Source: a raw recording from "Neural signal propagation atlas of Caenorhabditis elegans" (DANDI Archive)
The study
The authors activate single head neurons one at a time with a cell-sized two-photon spot, usually about every 30 s, while imaging calcium across the head, to ask how activity passes between neurons and how this compares with the anatomical wiring.

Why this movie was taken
It is an excerpt of one of 113 wild-type-background recordings, not chosen for what it shows. Worm 84 is an immobilized, awake L4 (AML462) expressing nuclear GCaMP6s (brighter with more calcium) and the light-activated actuator GUR-3/PRDX-2 throughout its neurons. Left: fluorescence. Right: dF/F against the first 7 s, orange up, blue down, saturating at +/-100%, each frame averaged with the one before. Each frame is a maximum projection of about 25 planes, 2 per second, 0 to 58.99 s. Pulses: ADFL, 7.6 to 8.1 s (ring 38% from left, 43% from top); an unidentified neuron, 39.3 to 39.8 s (51%, 51%). The ring appears 3 s before each pulse and is red during it. Depth is lost and motion and bleaching are uncorrected; movement gives paired orange and blue edges, and a flash only during a pulse may be laser artefact. Scale not recorded.

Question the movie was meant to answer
Does calcium change in the targeted neuron or in others around each pulse, and if so where, when and in which direction?

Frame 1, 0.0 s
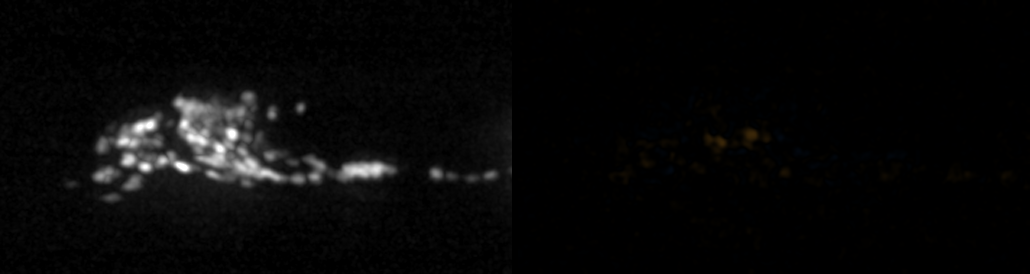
The worm's head nervous system is at rest before any stimulation, with nuclear GCaMP6s reporting calcium in each neuron's nucleus, a slowed readout of its activity. Nuclei of the anterior ganglion lie toward the nose, and a dark, nucleus-poor gap behind them probably marks the nerve ring, where head neurons make most of their synapses and gap junctions. Behind it crowd the dorsal, lateral and ventral ganglia, then a compact group that fits the retrovesicular ganglion and a row of ventral cord motor neurons. Many C. elegans neurons signal with graded potentials, and voltage-gated calcium entry follows depolarization. Neuropeptides can also carry signals between cells with no direct wiring.

The experiment will excite ADFL, a serotonergic chemosensory neuron of the amphid, through light-activated GUR-3/PRDX-2, and later an unidentified neuron, to see which others follow.

Nuclei already differ in brightness, which reflects expression and depth as well as calcium. A few in the mid-head ganglia sit modestly above their own 7 s average, while most are near baseline. As no pulse has come, this is probably spontaneous activity in an awake brain, though early bleaching or slight movement could contribute.

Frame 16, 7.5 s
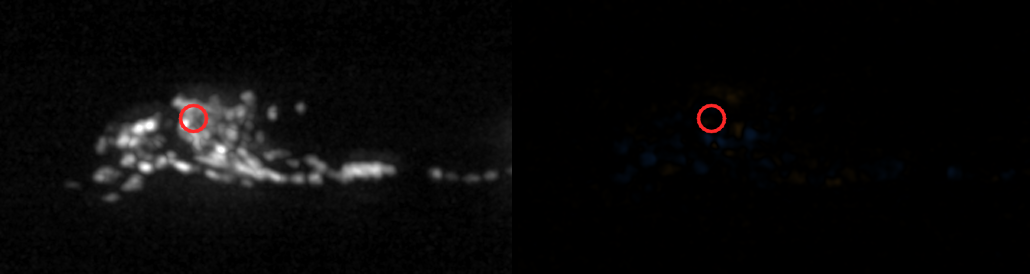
ADFL has shown no clear calcium rise by the start of its pulse: within the ring, its nuclear signal stays near baseline. That is expected this early, because GUR-3/PRDX-2 must turn light into an inward current, probably through hydrogen peroxide sensing, before calcium enters the soma and reaches the nucleus. Averaging with the previous frame dilutes any fast onset further.

The network is already shifting on its own. A nucleus in the mid-head ganglia, behind and slightly ventral to ADFL, began above its average, returned to it within a few seconds, and is now about 20% below. From about 6 s, a ventral cord nucleus, a mid-head group just ventral to ADFL and a bright ventral nucleus also begin to fall, while the cell beside the first nucleus, on its ADFL side, begins a faint rise. Because these changes precede stimulation, they are not responses to ADFL; opposite changes in separated cells are more like a spontaneous change of network state than bleaching, though slight movement could contribute to the adjacent pair.

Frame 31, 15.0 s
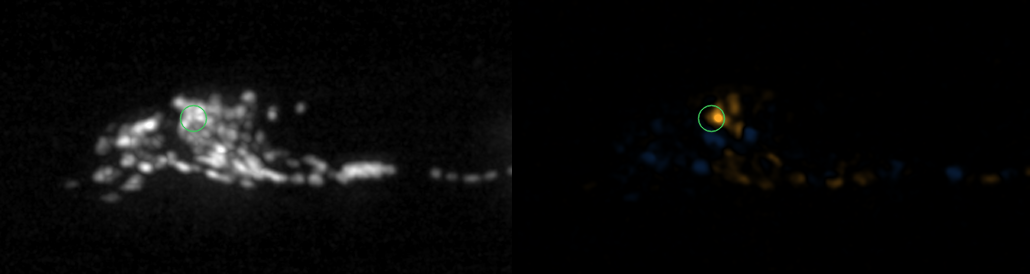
ADFL has probably responded to its pulse with a strong, sustained calcium rise. A brief flash across the ring at 8.0 s largely drops away by 8.5 s, so it is probably laser light. The nucleus at the posterior side of the ring then climbs steeply from about 9.5 s, more than doubles by 10 to 11 s, and stays high to 15.0 s. Outlasting the light by seconds fits GUR-3/PRDX-2 depolarizing the cell and opening voltage-gated calcium channels; slow nuclear GCaMP6s and continuing actuator current could both prolong the signal. Because depth is collapsed, an overlapping neighbour cannot be excluded.

A nucleus just dorsal and posterior to ADFL rises more gradually, from about 10 s until about 14 s, a candidate for signalling from ADFL, though stray excitation could also reach so close a cell. Modest rises in the ventral ganglion are harder to assign. The posterior neighbour that was already declining falls further beside a rising one, and both changes began before the pulse. The ventral dip and the mid-head dip also began earlier and simply continue, whereas the brightest anterior nucleus starts to fall only after about 10 s. That timing alone does not establish inhibition by ADFL, since its fall resembles the earlier ones.

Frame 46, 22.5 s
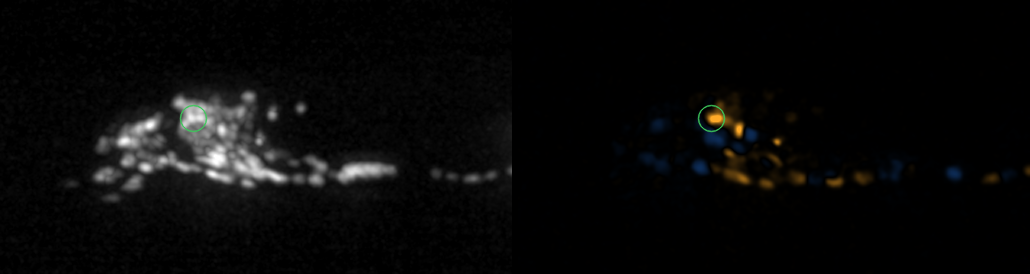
ADFL is still holding high calcium more than 14 s after its pulse ended, with no clear sign of recovery, so either the actuator current or the cell's own calcium entry is probably outlasting the light. From about 17 s its bright area spreads forward within the ring as a second peak appears, so an overlapping nucleus has probably joined it.

The neighbours now diverge. The dorsal-posterior candidate holds a plateau from about 14 to 18 s and fades by 22.5 s, so its rise was transient while ADFL's persists. The nucleus posterior and slightly ventral to ADFL, already rising faintly before the pulse, strengthens steadily while the cell beside it keeps falling. Farther back, at the posterior edge of the mid-head ganglia, a small nucleus begins to rise near 17.5 s and brightens without a matching dip, so its calcium is probably rising. Ventral ganglion nuclei also climb gradually. Late onsets could reflect multi-step or extrasynaptic signalling, such as serotonin or neuropeptides, but spontaneous activity fits equally well.

The anterior and ventral nuclei that were dimming continue to fall, to roughly a third or more below baseline. Their smooth, continuing slide looks more like calcium declining from an earlier active state than a timed response to ADFL.

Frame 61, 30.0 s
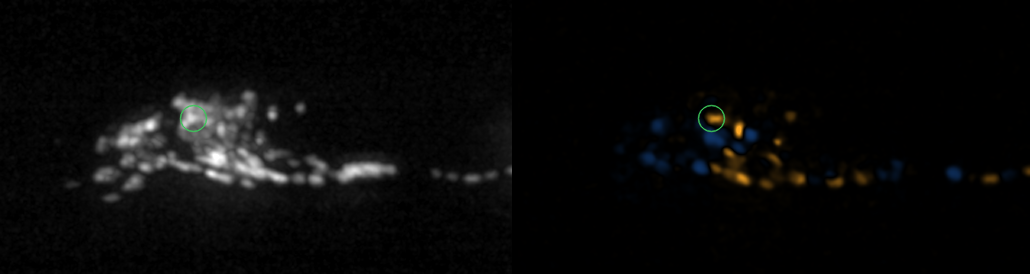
ADFL is now beginning to recover: its calcium is still high through about 25 s, then eases from about 26 s and is clearly weaker, near half its peak in the posterior nucleus, by 30.0 s. The decline begins about 18 s after the light ended, longer than GCaMP6s decay alone would explain. Calcium entry probably outlasted the pulse, and pumps are now clearing it as the actuator current or the cell's own channels shut down. Bleaching is an unlikely cause, because the ventral ganglion nuclei keep brightening over the same seconds.

The small posterior nucleus peaks near 26 s and is fading by 30.0 s, so its late rise was transient. In contrast, the nucleus posterior and slightly ventral to ADFL stays high with only flicker, and the ventral ganglion rises continue, one nearly levelling while others are still gaining. These cells therefore do not follow ADFL's decline, which suggests self-sustained or independent activity, or a slow modulatory effect. The reductions just ventral to ADFL and in the anterior ganglion deepen smoothly without a step, which gives no new evidence of inhibition.

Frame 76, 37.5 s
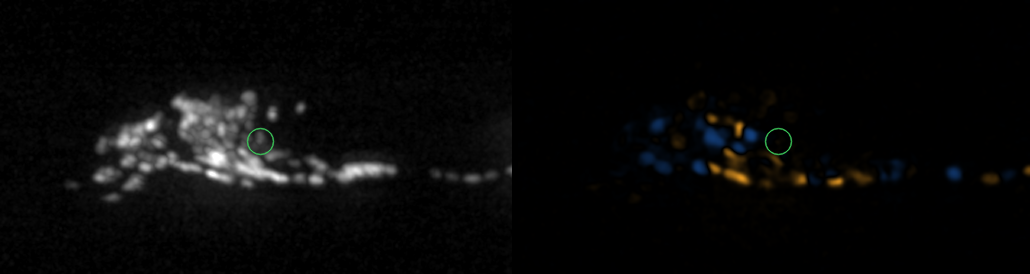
ADFL has lost most of its evoked calcium rise: its signal falls fastest between about 30 and 34 s, then levels into a weak residue, so clearance is now outpacing entry. The posterior part of the bright area, where the response began, returns almost to baseline. The remainder lies toward the front, so it probably belongs largely to the overlapping nucleus suspected when the signal spread forward.

The nucleus posterior and slightly ventral to ADFL stays high through 36 s, then weakens by 37.5 s. One late drop cannot distinguish calcium decline from slight movement. The front ventral nucleus keeps climbing while the rest of the ventral ganglion remains elevated, and the anterior and mid-head reductions deepen slowly. A nucleus near the anterior ganglion becomes weakly active from about 32.5 s and holds there; more than 24 s after ADFL's pulse, this is probably spontaneous.

The next target, at the posterior edge of the mid-head ganglia, is the same small nucleus that rose and faded between about 17.5 and 36 s. It is now near baseline, having more than doubled its signal without being targeted. Whether that transient was spontaneous or followed ADFL, this cell can activate without its own pulse, so a later rise in it cannot be credited to the light by its presence alone.

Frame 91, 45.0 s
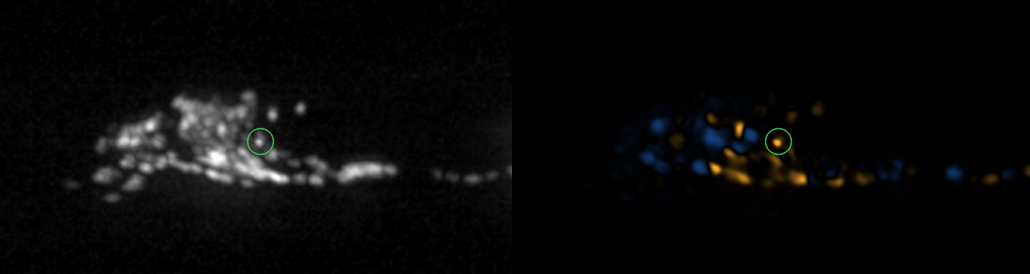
The second target has probably responded to its pulse with a delayed calcium rise. Its signal jumps at 39.5 s and is nearly gone in the next volume; the faint glow at 40.0 s is that flash carried over by averaging, so it is probably laser light and suggests that the aim was on this nucleus. The nucleus then brightens from about 42 s, passes half its maximum by 43 s and is strongly up at 44.0 and 45.0 s, well after the light ended. The lag fits GUR-3/PRDX-2 current building until voltage-gated channels admit calcium, slowed further by the nuclear readout. The same cell had an almost comparable rise before its pulse, however, so coincidence remains possible; the new rise is faster, taking about 3 s where the earlier one took about 9 s, which favours a response.

Two isolated dorsal nuclei near the target also change. The nearer one shows paired rises and falls at 42.5 s, which suggests slight movement. The more posterior one rises from about 42 s without a matching dip, a candidate follower. A ventral nucleus strengthens too, but it was already climbing before the pulse. Because these rises overlap the target's own, signalling from it remains unproven.

The nucleus behind ADFL is strong again, so its weakening at 37.5 s was flicker rather than recovery. The anterior reductions generally persist.

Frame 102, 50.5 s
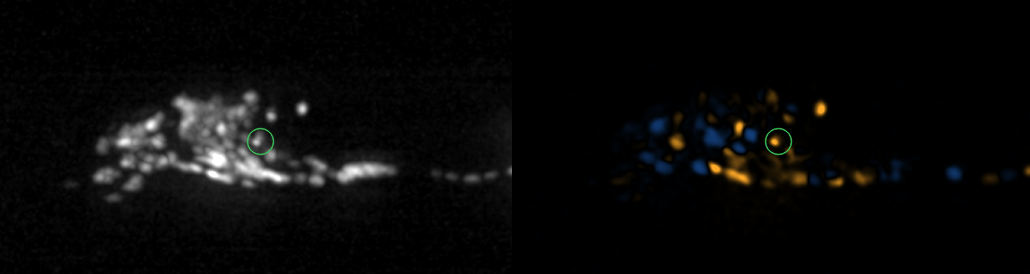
The second target is holding its calcium rise about 10 s after its pulse ended, easing only slightly by 50.5 s. As with ADFL, calcium entry probably outlasts the light, though slow nuclear GCaMP6s contributes.

The more posterior of the two isolated dorsal nuclei is the best candidate follower, but a weak one. It climbs gradually from about 42 s and reaches its strongest level near 50.5 s, with no matching dip beside it. Yet the distant nucleus near the anterior ganglion, which was active before this pulse, climbs over the same seconds and flickers in step with it, while the target and the nearer dorsal nucleus tend to flicker the opposite way. Such shared flicker in separated cells points to slight movement, including in depth, so part of the climb may be displacement and part a shared spontaneous rise. A slow or multi-step signal from the target could still contribute, but one pulse cannot show it.

The ventral nucleus that strengthened earlier weakens while the target stays high, so it does not track the target. Most standing reductions continue without a new step. One anterior nucleus does fall by roughly 30% between 41 and 49 s, but it had been brightening before that and fell similarly before this pulse, so inhibition by the target remains unsupported.

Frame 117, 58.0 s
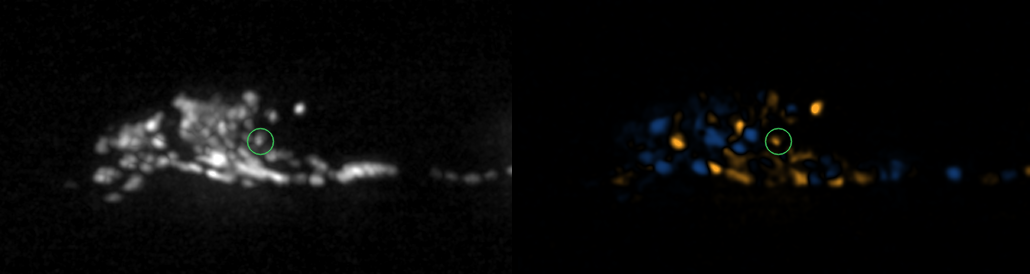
The second target is still holding a raised calcium signal 18 s after its pulse ended, much as ADFL did, so prolonged calcium entry is again the likely cause. It stays high through 57.0 s and has dropped at 57.5 and 58.0 s. This could be the start of recovery, but the nucleus behind ADFL weakens in the same seconds while the posterior isolated dorsal nucleus and the one near the anterior ganglion brighten. Changes this abrupt and opposite in separate cells suggest slight movement, including in depth.

The dorsal nucleus stays elevated from about 50 s with no further net climb but fluctuates, weaker at 52.0 s and stronger again near 54 and 58 s. The nucleus near the anterior ganglion varies with it, so this dorsal cell remains only a possible follower.

Ventral activity persists, with the front ventral nucleus near its maximum while another eases. The anterior and mid-head reductions now stand roughly 50 to 65% below baseline in the strongest cases, reached by a gradual slide with no clear shared break at the second pulse. The typical nucleus has lost only about 5%, so bleaching cannot explain them and a real calcium decline is more likely. ADFL probably responded and the second target may well have; downstream excitation remains tentative and inhibition undemonstrated.

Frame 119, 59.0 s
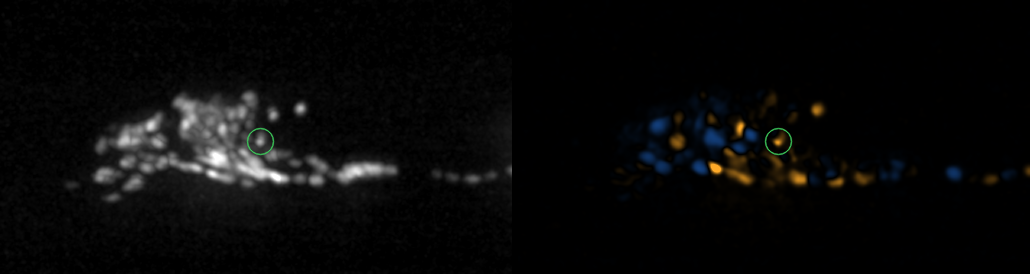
The second target remains raised to the end: its calcium signal strengthens a little from 58.0 to 59.0 s, so part of the drop at 58.0 s was probably brief displacement. It stays below its level of a few seconds earlier, so an early recovery cannot be excluded. The posterior isolated dorsal nucleus and the one near the anterior ganglion, which had brightened as the target dimmed, now weaken together while remaining above baseline. That reversal in separate cells within a second fits a small tissue shift better than coordinated signalling. The nearer dorsal nucleus loses its dip and turns faintly positive, probably for the same reason.

The target thus ends still elevated about 19 s after its light ended, and its decay cannot be timed here. ADFL began falling after about 18 s, which is compatible with slow shutdown of actuator current or calcium entry in both cells. Ventral activity and the older reductions change little in this last second. With one pulse per target, and a second target that had also been active without a pulse, the possible followers remain unproven and no inhibition is demonstrated.

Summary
Neurons in the worm's head signal through synapses, gap junctions and extrasynaptic messengers, and nuclear GCaMP6s reports their activity with a lag. Before any pulse, the network was already changing: several mid-head, ventral and ventral cord nuclei had begun to fall by 7.5 s, and one neighbour of ADFL had begun to rise. ADFL's probable response climbed steeply from about 9.5 s, after a laser flash at 8.0 s, and stayed high until about 25 s. It then fell, fastest at 30 to 34 s, leaving a weak residue that probably belongs to an overlapping nucleus. Meanwhile a close dorsal-posterior neighbour rose and faded, with a plateau at 14 to 18 s, and ventral ganglion nuclei climbed and mostly stayed up. The second target rose and faded once without its own pulse, from about 17.5 to 36 s, then brightened again from about 42 s, after its pulse, and was still elevated at 59.0 s. GUR-3/PRDX-2 probably depolarized ADFL, and perhaps the second cell, and opened voltage-gated calcium channels, with entry outlasting the light. An isolated dorsal nucleus also rose after the second pulse, but it flickered together with a distant nucleus, which suggests tissue movement in depth.

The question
The movie answers this partly. Calcium probably rises in ADFL, from about 9.5 s and still high at 15.0 s. The second target rises from about 42 s and is still up at 59.0 s; the rise is faster than its earlier one, which favours a response, but a single pulse cannot exclude coincidence. Both rises outlast the light, so neither is a laser flash, although overlapping nuclei cannot be excluded. Elsewhere, the best candidates are increases: the dorsal-posterior neighbour of ADFL (10 to 22 s) and, more weakly, the posterior isolated dorsal nucleus (42 to 59 s). Stray excitation, spontaneous activity or movement could explain these. Decreases in the anterior and mid-head ganglia deepen gradually to roughly 50 to 65%; several began before ADFL's pulse and most show no break at the second, so inhibition is not shown.

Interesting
1. ADFL held calcium high for about 18 s after a 0.5 s pulse, and the second target stayed up for at least 19 s. In other worms of this dataset, activated ASHL and URXR also rose over a few seconds and stayed above baseline for about 20 s or more, while BAGL returned within about 15 s. This could reflect lingering actuator current or a plateau-like state of the cells themselves. I am fairly confident of the persistence but not of the cause. Varying pulse length, recording voltage, and using an actuator that closes faster would separate these.

2. The second target's untargeted transient, about 9 s after ADFL's pulse, was almost as large as its rise after its own pulse. It could be spontaneous or driven indirectly by ADFL. Confidence in the event is high, in its cause low. Long unstimulated recordings, repeated ADFL pulses and interleaved sham pulses would tell.

3. Many nuclei drift slowly in opposite directions, starting before ADFL's pulse: neighbouring ventral cord nuclei, probably motor neurons, diverge, the front one falling about 75% and the one behind rising, while ventral ganglion cells climb and anterior cells dim. In other whole-brain recordings, including immobilized worms, B-class motor neurons and their ensemble activate antagonistically to the AVA ensemble and A-class motor neurons [PMC6158224], so the worm may have been changing motor state. Bleaching is unlikely, because the typical nucleus lost only about 5%. Confidence in this reading is low. Serotonin from ADFL could still help sustain the ventral activity. Identifying the cells, a calcium-independent reference, and tph-1 or unc-31 mutants would test these.

